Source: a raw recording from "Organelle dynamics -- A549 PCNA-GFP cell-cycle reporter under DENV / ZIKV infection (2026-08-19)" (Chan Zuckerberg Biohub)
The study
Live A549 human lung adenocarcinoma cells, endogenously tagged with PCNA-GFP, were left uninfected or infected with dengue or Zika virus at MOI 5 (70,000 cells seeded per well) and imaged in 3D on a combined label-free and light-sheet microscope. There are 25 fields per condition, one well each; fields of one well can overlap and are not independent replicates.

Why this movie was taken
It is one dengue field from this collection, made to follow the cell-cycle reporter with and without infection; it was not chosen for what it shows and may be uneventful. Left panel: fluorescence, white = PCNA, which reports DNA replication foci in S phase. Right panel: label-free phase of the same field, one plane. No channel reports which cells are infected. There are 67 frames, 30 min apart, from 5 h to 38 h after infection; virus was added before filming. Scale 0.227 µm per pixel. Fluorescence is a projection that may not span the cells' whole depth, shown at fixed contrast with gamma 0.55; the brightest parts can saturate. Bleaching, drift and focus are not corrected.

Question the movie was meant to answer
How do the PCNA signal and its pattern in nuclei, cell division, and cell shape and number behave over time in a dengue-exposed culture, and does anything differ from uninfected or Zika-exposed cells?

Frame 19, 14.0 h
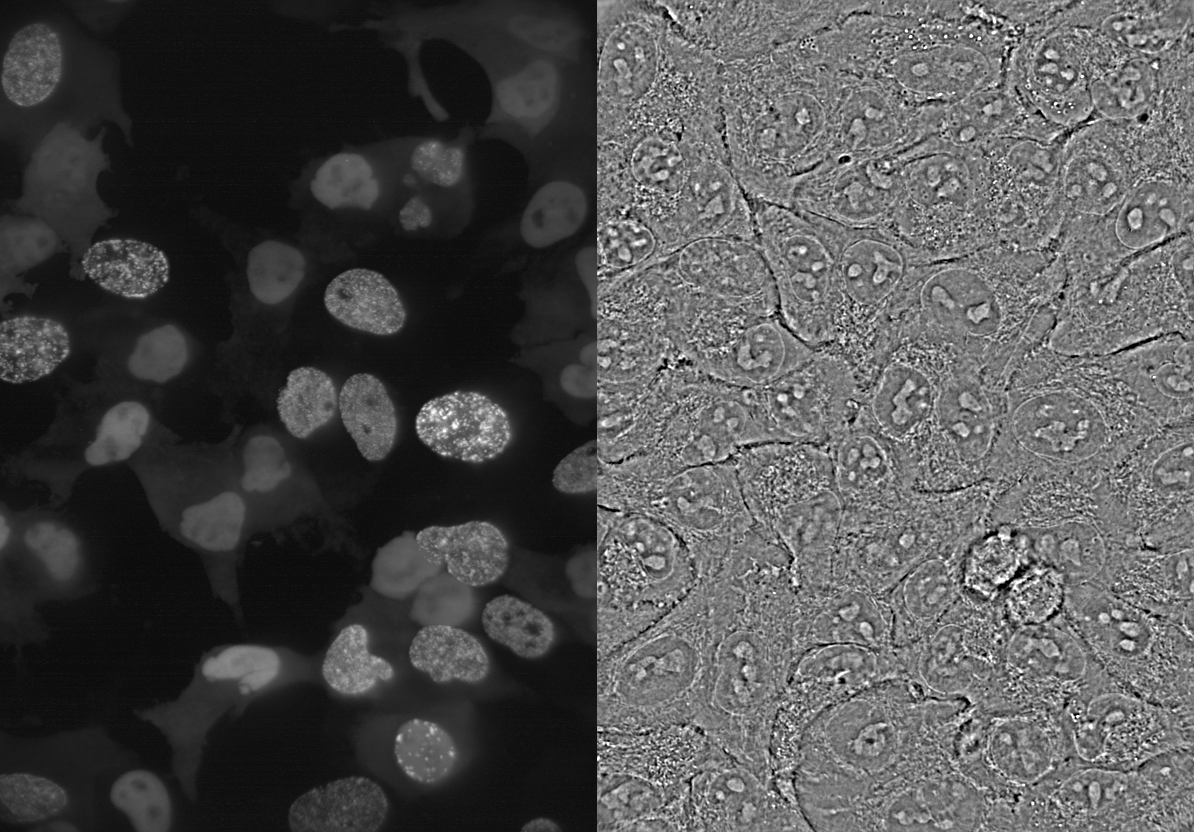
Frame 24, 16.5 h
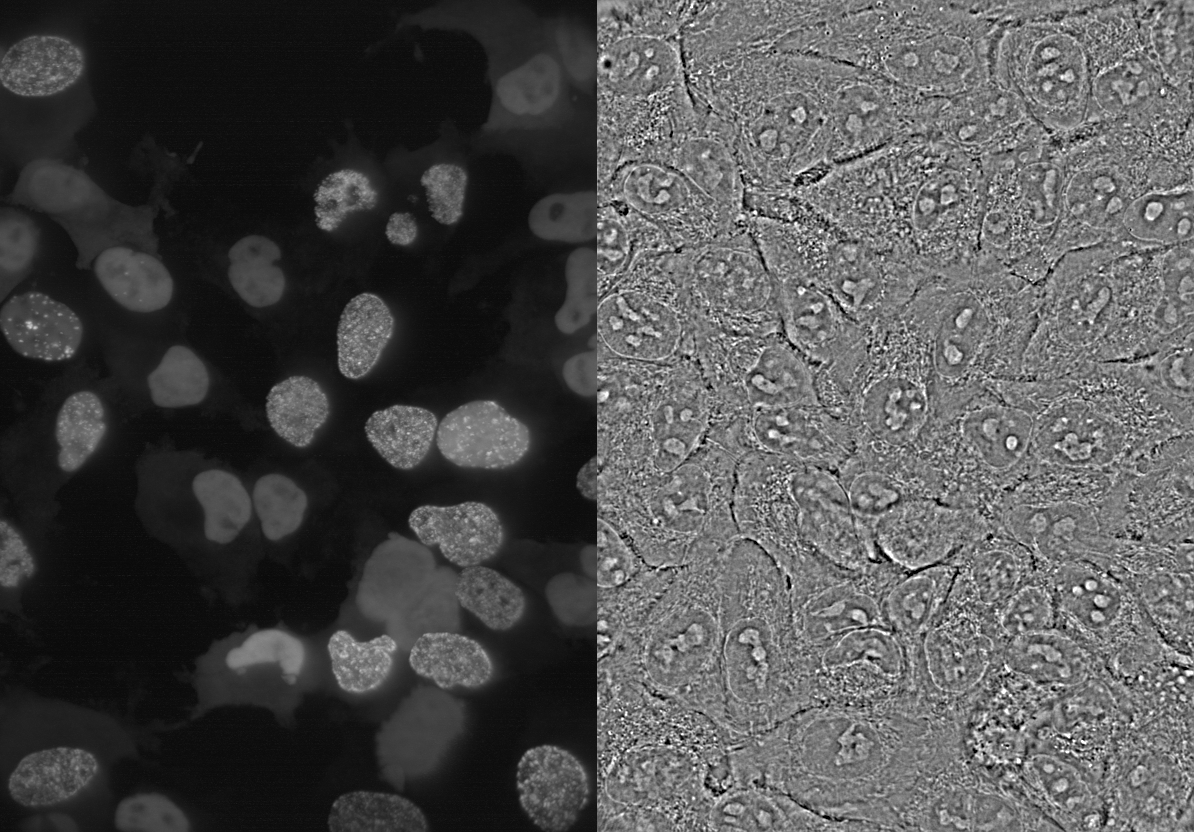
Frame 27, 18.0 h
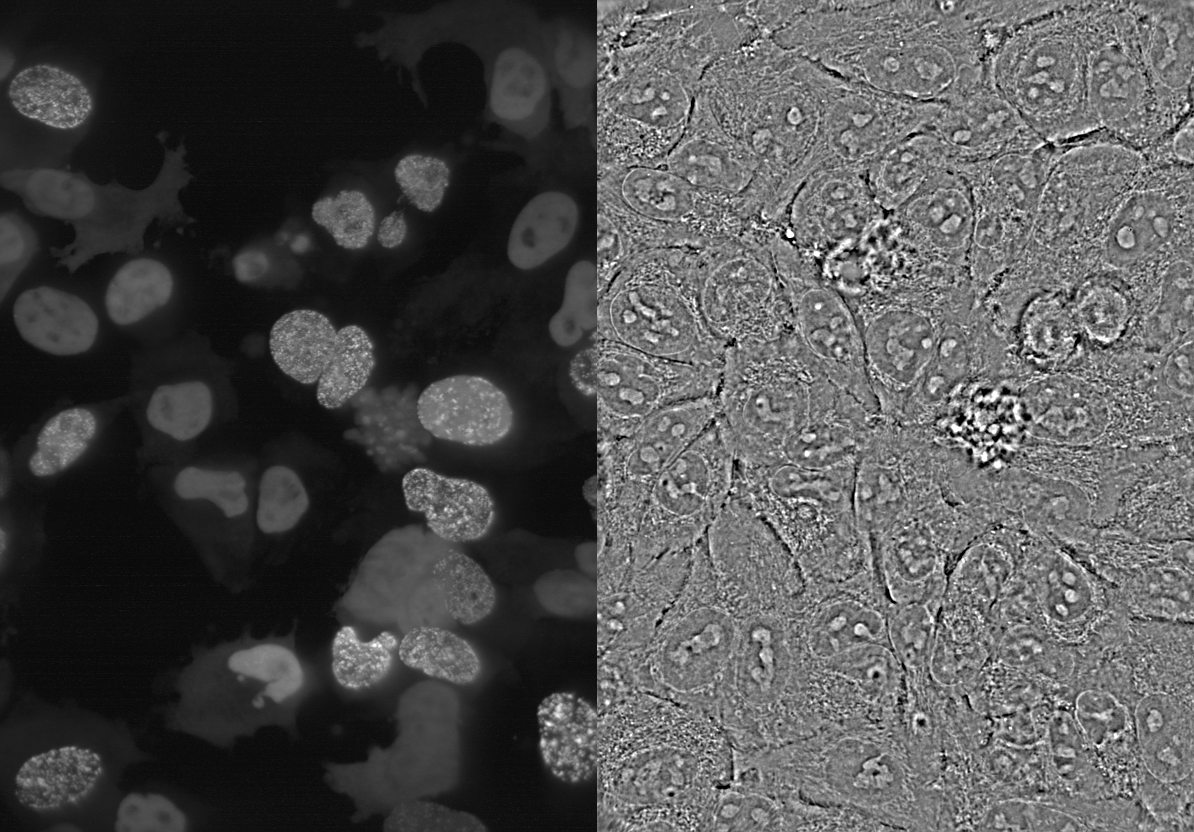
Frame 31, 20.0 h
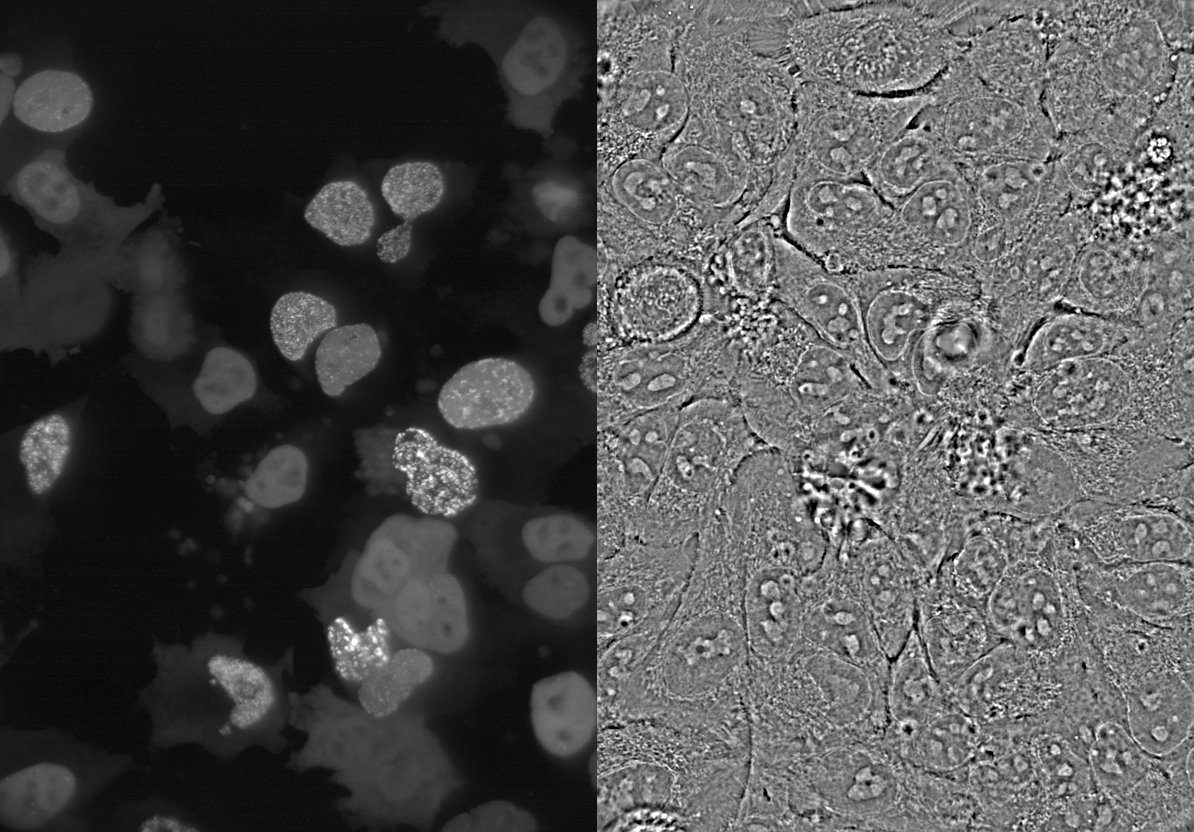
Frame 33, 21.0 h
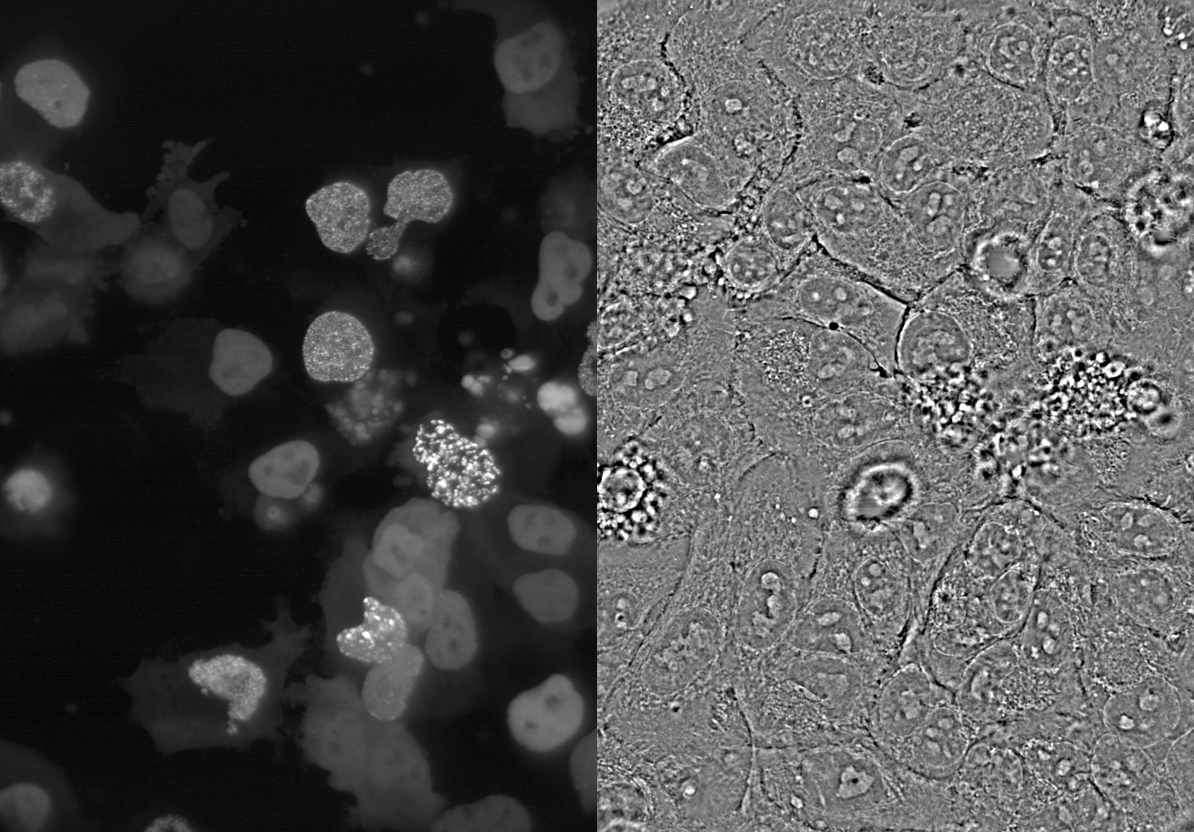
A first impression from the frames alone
Delayed return of PCNA to daughter nuclei in divisions after 14 h. Seen: daughters of several divisions before about 12.5 h show PCNA-filled nuclei within roughly 0.5-1 h of dividing. Daughters born at 14.0 and 16.0 h form an evenly PCNA-filled sheet and regain clear nuclei only about 3-6 h later. Established: post-mitotic PCNA return needs a sealed envelope and working pores, and dengue and Zika NS3 protease has been reported to target nucleoporins. Inference: infection could impair nuclear import or reassembly. Against this, the 14.0 h mother already had conspicuous cytoplasmic PCNA from 5 h, so an expression or import trait of that lineage may suffice, and the cells overlap.

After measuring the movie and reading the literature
Some newborn nuclei refill with PCNA slowly
After two later divisions in this dengue-exposed field the daughter nuclei took 3 to 6 hours to fill clearly with the replication protein PCNA, but slow refilling also follows some uninfected divisions and goes with mothers that already had much PCNA in the cytoplasm, so the virus is not shown to be the cause.

What could not be tested comes first. No channel marks infected cells, there is one well per condition, and there is no import reporter, pore stain or single-plane fluorescence. The cause of the delay is therefore untested.

What is seen is real. PCNA leaves the nucleus at mitosis and must be re-imported by the daughters. In the main dengue field, 3 of 3 measured early divisions (8.0-12.0 h) have visible nuclei within 0.5-1 h and nucleus-to-cytoplasm ratios of 1.9-3.3 at 1 h. Both named later divisions are slow. The 14.0 h daughters measure 0.7-0.9 for 2 h, and phase shows outlined nuclei that are darker in PCNA than the cytoplasm; they are clear only at 5-6 h. The 16.0 h daughters measure about 1.1 and are clear at 3-4 h. The projection and overlap lower such ratios and may exaggerate the 16 h case, but do not readily produce dark nuclei.

Slow return also occurs without virus, in 3 of 10 uninfected divisions (28 h, one daughter 0.97, sister 1.54; 26 h, 1.2; 36.5 h, 0.55). They are not perfect matches: in two a faint nucleus is visible early, and the third, the only one with dark nuclei, is an abnormal three-way division that is followed for just 1.5 h before the movie ends.

Counting late divisions alone leans towards dengue: 3 of 3 slow, against 3 of 8 uninfected, p = 0.18. Two more dengue divisions were too overlapped to score but also read low. Zika gave 0 slow of 2.

The better predictor is the mother. Among 18 divisions, 5 of 5 mothers with a ratio of 5.3 or less had slow daughters, 3 dengue and 2 uninfected, against 1 of 13 with 8.7 or more. The pooled rank correlation is 0.72. It is weaker in the uninfected divisions alone (0.45, p = 0.19), one tight uninfected mother had a slow daughter, the cut-off was chosen afterwards, and the divisions are not independent. Infection might itself make mothers leaky; these data cannot separate that.

The nearest opened paper reports dengue and Zika protease damaging nucleoporins, without divisions in the passages read; another opened paper describes PCNA spreading at envelope breakdown. What is left as new is the mother-daughter association, provisional. A dengue-specific import defect is not supported, nor excluded. The deciding test is mother and daughter ratios for every division in all 25 fields per condition, in single planes, with an infection marker.

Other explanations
1) Dengue impairs import or reassembly (about 20%). Deciding tests could not be run: no infection marker, no import reporter, no pore staining, one well per condition. For: measurable dengue divisions from 14 h on are slow in 3 of 3, against 3 of 8 uninfected from 18.5 h on (two-sided Fisher p = 0.18); in two of the three slow uninfected divisions a faint nuclear outline is already visible by 0.5-1 h, so they are milder; the only uninfected nuclei darker than cytoplasm come from an abnormal three-way division (0.55-0.59 through +1.5 h). Published NS3 cleavage of nucleoporins. Against: all three slow dengue divisions had leaky mothers, as did two slow uninfected ones; Zika 0 of 2 slow (1.75, 1.76 at +1 h); neighbouring interphase nuclei keep bright PCNA. Infection could itself make mothers leaky, which this cannot separate; the first reader says the 14 h mother was leaky from 5 h after infection (I measured it only at 13 h).
2) Projection or overlap (about 10%). For: stacked, rounded daughters. Against: dark nuclei in 14 h daughters; spread uninfected cells with low N/C.
3) Time in culture or light (about 5%). For: the 3 slow uninfected divisions are at 26 h or later. Against: uninfected divisions at 30 h (1.48, approximate mask) and 36.5 h (1.64, 1.76) are not slow.

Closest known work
Nearest: PMC7354628 (opened at passages). Dengue and Zika NS3 protease reduces or redistributes Nup153, Nup98, Nup62 or TPR, by blot and staining at 12-48 h. Same: viruses, proposed mechanism. Differs: fixed or lysed cells; no post-division import in the passages read.
PMC5464964 (opened at passages): endogenous mRuby-PCNA spreads into the cytoplasm at envelope breakdown and nuclear level is low for 8-10 h after mitosis. Same: reporter behaviour. Differs: uninfected; no slow-return class or mother effect in the passages read.
PMC13561880 (opening only): Nup62 degradation in mitosis arrests pore assembly. PMC11429855 (opening only): degrading RanGAP1 or Nup93 in mitosis prevents nucleocytoplasmic transport being set up. Both: no virus, no PCNA seen in the opening.
Left as new: only the association between a mother's cytoplasmic PCNA and slow return in daughters, in 18 divisions.

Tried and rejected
A check daughter discs were partly off moving nuclei; daughters were redone with drawn discs and masks. Discarded: 0127 frames 38 and 40 second discs (cytoplasm disc at the cell edge or on the nucleus); Zika frame 16 second mask; dengue 0128 frames 31 and 44 (1.10; 1.27 and 1.35), whose masks missed or merged overlapped nuclei: both values are low and would, if accepted, favour the dengue rival (5 of 5). Uninfected frame 51 (1.48 at +1 h, 1.59 at +2 h) used a mask merging both daughters and is approximate. The mask method reads lower than discs (9.5 h check 2.04 against 2.67), so control quickness is not inflated by it. The 18.0 h main division carries almost no PCNA. Single planes and pore staining are unavailable.

